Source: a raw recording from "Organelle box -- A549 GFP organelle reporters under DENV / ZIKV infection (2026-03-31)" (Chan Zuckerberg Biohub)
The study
Live A549 human lung adenocarcinoma cells, each well carrying one GFP-tagged organelle marker, were imaged in 3D every 6 hours on a spinning-disk confocal under four conditions: two uninfected replicate wells, a dengue-infected well and a Zika-infected well.

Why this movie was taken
It is one of nine fields of the TOMM20 marker in dengue well C2, part of a systematic collection; it was not chosen for what it shows. Left: GFP-tagged TOMM20 (mitochondrial outer membrane), a maximum projection that may not span the full cell depth, shown at reduced size with gamma 0.7 and fixed contrast; the brightest parts can saturate. Right: label-free phase, one plane, reconstructed from brightfield. Scale 0.352 µm per pixel. Only four frames, at 0, 6, 12 and 18 h after the first; filming began a few hours after virus was added, and no dose is given. No channel reports which cells are infected. Cells can move, divide or detach unseen between frames. Bleaching, drift and focus were not corrected. Fields of one well may overlap and are not independent replicates.

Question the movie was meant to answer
Do the amount, shape or distribution of the mitochondrial marker, or the cells' appearance and number in phase, change over 18 h in a dengue-exposed well, and if so how?

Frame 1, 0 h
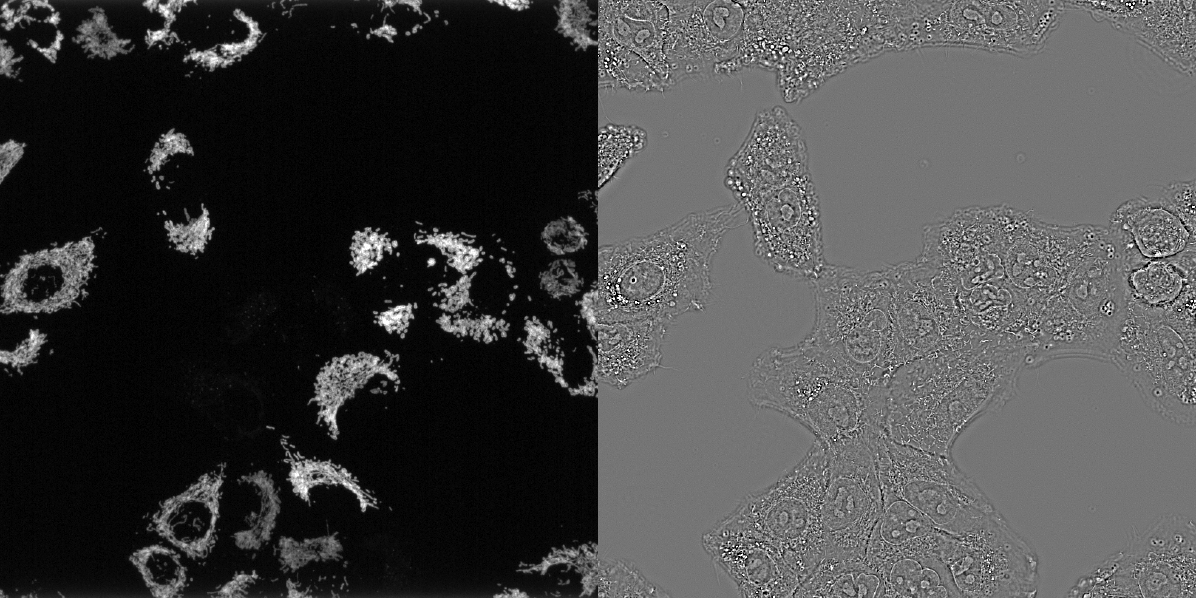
These A549 cells are lung epithelial tumour cells growing in loose islands, and their mitochondria carry GFP-tagged TOMM20, a receptor of the outer-membrane complex that imports nuclear-encoded proteins. Mitochondria normally fuse, divide and travel along microtubules, so their shape reflects the balance of these processes. Dengue replicates on ER membranes, which contact mitochondria. In other work, viral NS4B elongated mitochondria by restraining the fission factor DRP1, while the viral protease cleaved mitofusins and favoured fragmentation, so either direction is plausible here.

A few hours after virus addition, most cells are flat and attached, with clear nuclei and nucleoli and open substrate between islands. Mitochondria gather beside the nucleus, often as a one-sided crescent. Their form already differs between neighbours: some cells hold short rods and swollen-looking, ring-like units, since the label outlines the outer membrane, while others hold longer threads extending toward the periphery. TOMM20 signal also varies widely, and several cells visible in phase are almost unlabelled, probably because of uneven tag expression. Two adjacent rounded cells, with mitochondria surrounding a dark centre, are probably daughters of a recent division. Nothing identifies infected cells, so the fragmented networks cannot yet be attributed to dengue; they are the starting point for comparison.

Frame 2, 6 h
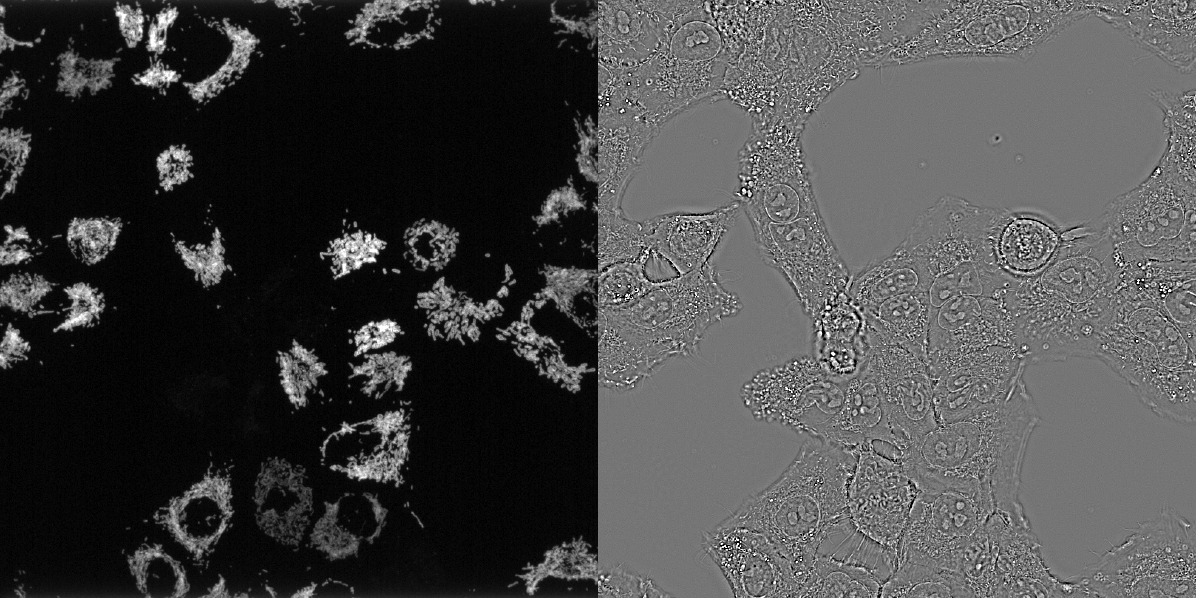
Over these six hours the cells moved, spread and divided, with no shared shift in mitochondrial form. The cover of the substrate rose from about 64% to 72%, and the elongated two-nucleus cell group has joined the upper island, enclosing a small opening on its left. The paired rounded cells are gone and flat cells occupy their place, which fits daughters respreading after division. To the left, a large cell with a ring of mitochondria has given way to several smaller labelled cells. Two of these are retracted and face each other across a gap spanned by fibres, so division is probable, though migration could contribute. Another cell is now round, with mitochondria encircling a dark centre and thin fibres still reaching the substrate; this is probably mitotic rounding.

The clearest mitosis is in a dim lower cell that has partly retracted on a fan of fibres. Its nuclear outline and nucleoli are gone, and worm-like condensed bodies, most likely chromosomes, lie inside it, as in late prophase or prometaphase. Its mitochondria, formerly a crescent on one side, now surround a dark central region, the redistribution expected when the nuclear envelope breaks down and the cell rounds.

Mitochondria still differ between neighbours: one lower-left cell keeps its threadlike perinuclear ring, while central cells hold short, thick rods as before. A compact, refractile pair with almost no TOMM20 signal could be dividing or dying. None of this singles out dengue.

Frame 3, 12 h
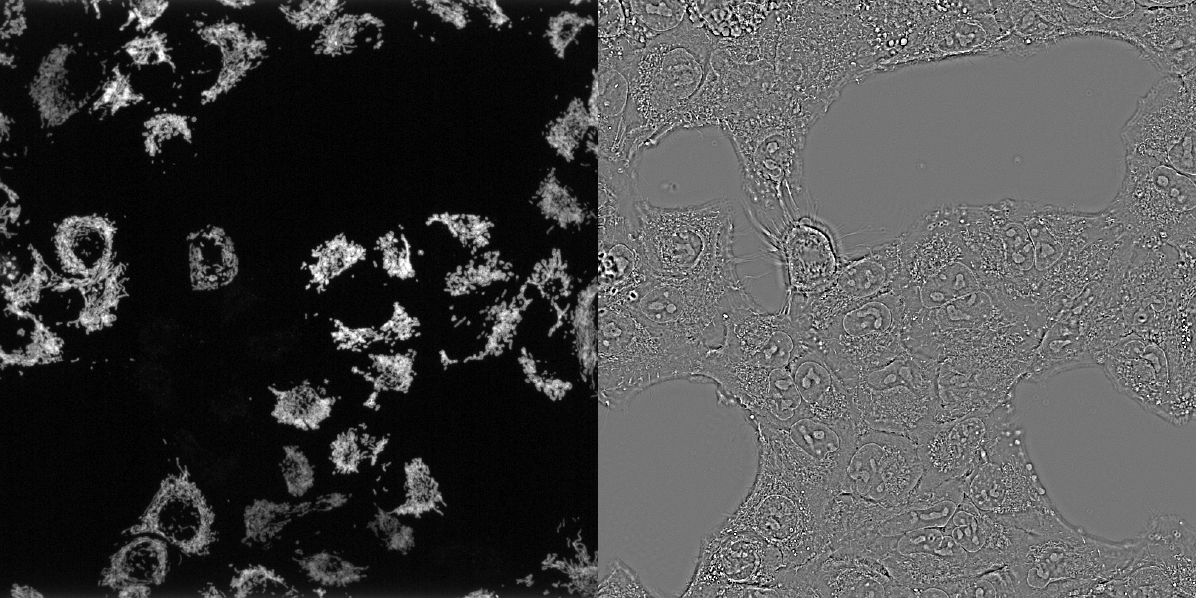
The island is still proliferating and spreading 12 h into filming, with cover now near 79% and no wave of cell loss. The cell rounded at 6 h has been replaced by flat cells with adjacent nuclei, with two new mitochondrial clusters nearby, supporting mitosis. The dim cell with condensed chromosomes at 6 h is also gone, and the two dim clusters in that area have become about four, as expected if it completed division. The nearly unlabelled refractile pair likewise seems to have respread as two flat cells with adjacent nuclei, so division now fits better than death. Lower down, one large mitochondrial crescent has given way to two clusters, probably again through division. Another cell has rounded on retraction fibres, its mitochondria changing from a crescent to a peripheral shell, as expected in mitosis. Spreading cells have also bridged the left and central islands with a broad sheet.

One possible loss stands out at the left border, where dark-rimmed refractile bodies lie over a flat cell beside a hazy, clumped patch of TOMM20. These are probably remains of a dying cell or large vacuoles; a single case does not point to dengue.

Mitochondrial form remains cell-specific. The lower-left perinuclear network is still threadlike, while central cells keep short rods and rings, with thread alignment in that group essentially unchanged since 6 h. There is no field-wide fission or elongation response.

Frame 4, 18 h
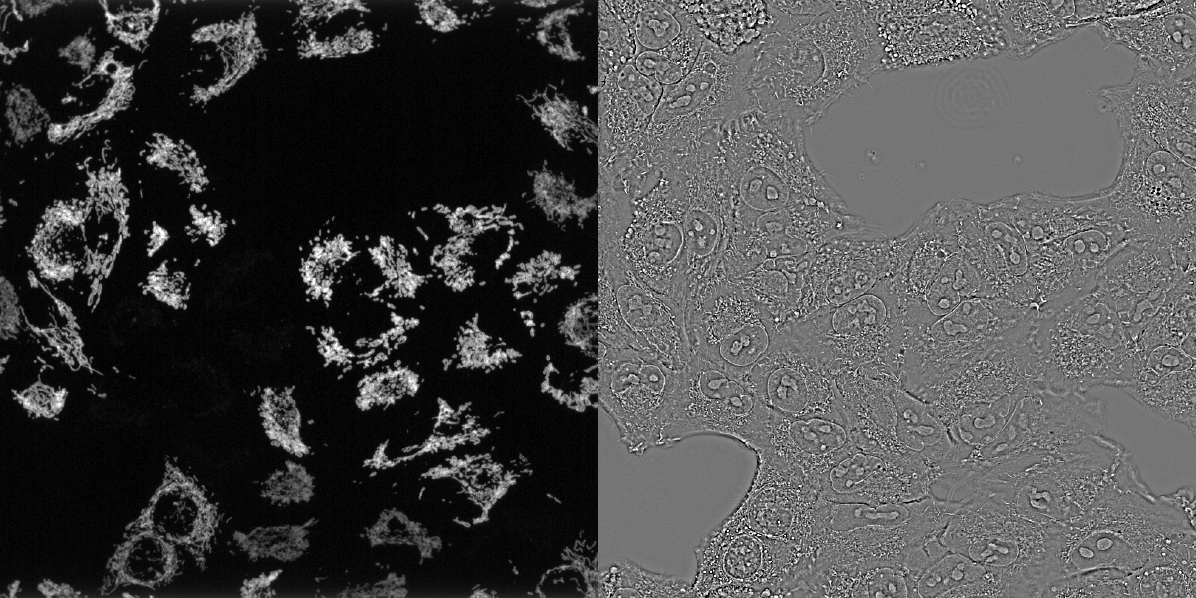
The island keeps expanding through 18 h, and cells now cover about 88% of the field. The cell rounded at 12 h has gone; small TOMM20 clusters and flat cells with clear nuclei lie nearby, consistent with division and respreading. Cells have filled both small openings between the left, upper and central islands and narrowed the larger ones, so growth and migration outweigh any loss. The dark-rimmed bodies and clumped TOMM20 patch at the left border are no longer seen; their remains may have been cleared or moved out of view.

Mitochondrial form still varies from cell to cell. On the left, a compact ring of closely aligned mitochondria has been replaced by a looser crescent of short, grain-like units, beside an elongated cell with long threads. The nucleus within the crescent lies nearly where the ringed nucleus was and shows a similar bright rim, so this is probably the same cell with a fragmented network, although an exchange of cells during six unseen hours is possible. Central cells keep short rods and rings, while the lower-left pair stays threadlike. A cell bordering the upper gap looks densely granular in phase yet retains TOMM20-labelled mitochondria; vesicles, stress or focus could explain this.

Over 18 h this field shows proliferation without a shared mitochondrial response. Dengue effects in individual cells, such as the grainy one, remain possible, but need an infection marker to test.

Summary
These A549 cells kept growing, dividing and migrating for 18 h after a dengue exposure that began before filming. TOMM20, an outer-membrane import receptor, outlines mitochondria whose form reflects fusion, fission, transport and cell shape. At 0 h most cells were flat, with mitochondria beside or around the nucleus, and a rounded pair was probably finishing division. At 6 h one dim cell was probably in early mitosis: its nuclear outline was gone, condensed chromosome-like bodies were visible in phase, and its mitochondria had redistributed around a dark centre. Other cells rounded at 6 h and 12 h, with mitochondria in a peripheral shell. By the next frame, flat cells and additional small mitochondrial clusters lay nearby, which fits mitosis and respreading, although no separation of daughters was caught. The cells joined the upper island by 6 h, bridged the left and central islands by 12 h and filled the small openings between them by 18 h. Mitochondrial form stayed mixed: central cells mostly held short, thick rods and rings, the lower-left cells kept threadlike networks, and the left island held both grainy and long mitochondria at 18 h.

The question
Partly answered. Cell cover rose from about 64% to 88%, and labelled mitochondrial clusters from roughly 30 to 37, through division and probably immigration. There was no wave of rounding or detachment; one probable dying or vacuolated cell appeared at the left border at 12 h. TOMM20 signal per covered area changed little (about 7% up), though gamma, saturation and limited depth limit any statement about amount. Mitochondria were redistributed as cells rounded, respread and crowded, but neither fragmentation nor elongation spread across the field. A score of local thread alignment, which separated the threadlike lower-left cells from the central rods at every time, fell slightly overall, by an amount that depended on settings and was no clearer than in one of three uninfected fields. Those uninfected fields also filled in (56 to 69%, 67 to 85% and 79 to 93%), gained clusters and showed mixed mitochondria, rounding and granular cells. Nothing here therefore needs a dengue explanation. The movie cannot exclude a slow or minority response: infected cells are unidentified, six-hour gaps hide events, and only a few fields of single wells were compared. In other A549 work, reduced mitochondrial mixing was reported 24 h after dengue infection [PMC4696832], so a change might also come later.

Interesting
1. Mitochondrial form seems to persist locally. The lower-left cells look threadlike in all frames, while central neighbours keep thick rods despite probable divisions. The left-island cell whose aligned ring probably became grainy by 18 h shows that form can also change. Related cells may inherit a fission–fusion state, or local crowding may set it. Confidence is moderate for the pattern, low for the cause. Lineage tracking every few minutes, with DRP1 and mitofusin staining, would test this.

2. Nearly unlabelled cells occur as neighbours in the central island and remain dim through 18 h, with about three faint cells at 0 h and about six by 12 h. They could be a clone that lost or silenced the tagged gene. An uninfected field also contains an unlabelled patch of cells, so dengue is not required. Confidence is moderate, as migration blurs identity. Sorting dim cells, regrowing them, genotyping the tag and staining total TOMM20 would tell.

3. A densely granular, knobbly cell lies at the upper edge from 6 h to 18 h, and another appears beside the upper gap at 18 h. Similar cells occur in uninfected fields, some from 0 h, so they are poor candidates for a dengue effect. Poor spreading, vesicles, lipid storage or stress could cause the look. Confidence is moderate that infection is not needed, low for the cause. Counting them across all wells, with lysosome, lipid, death and dengue NS3 staining, would separate these.

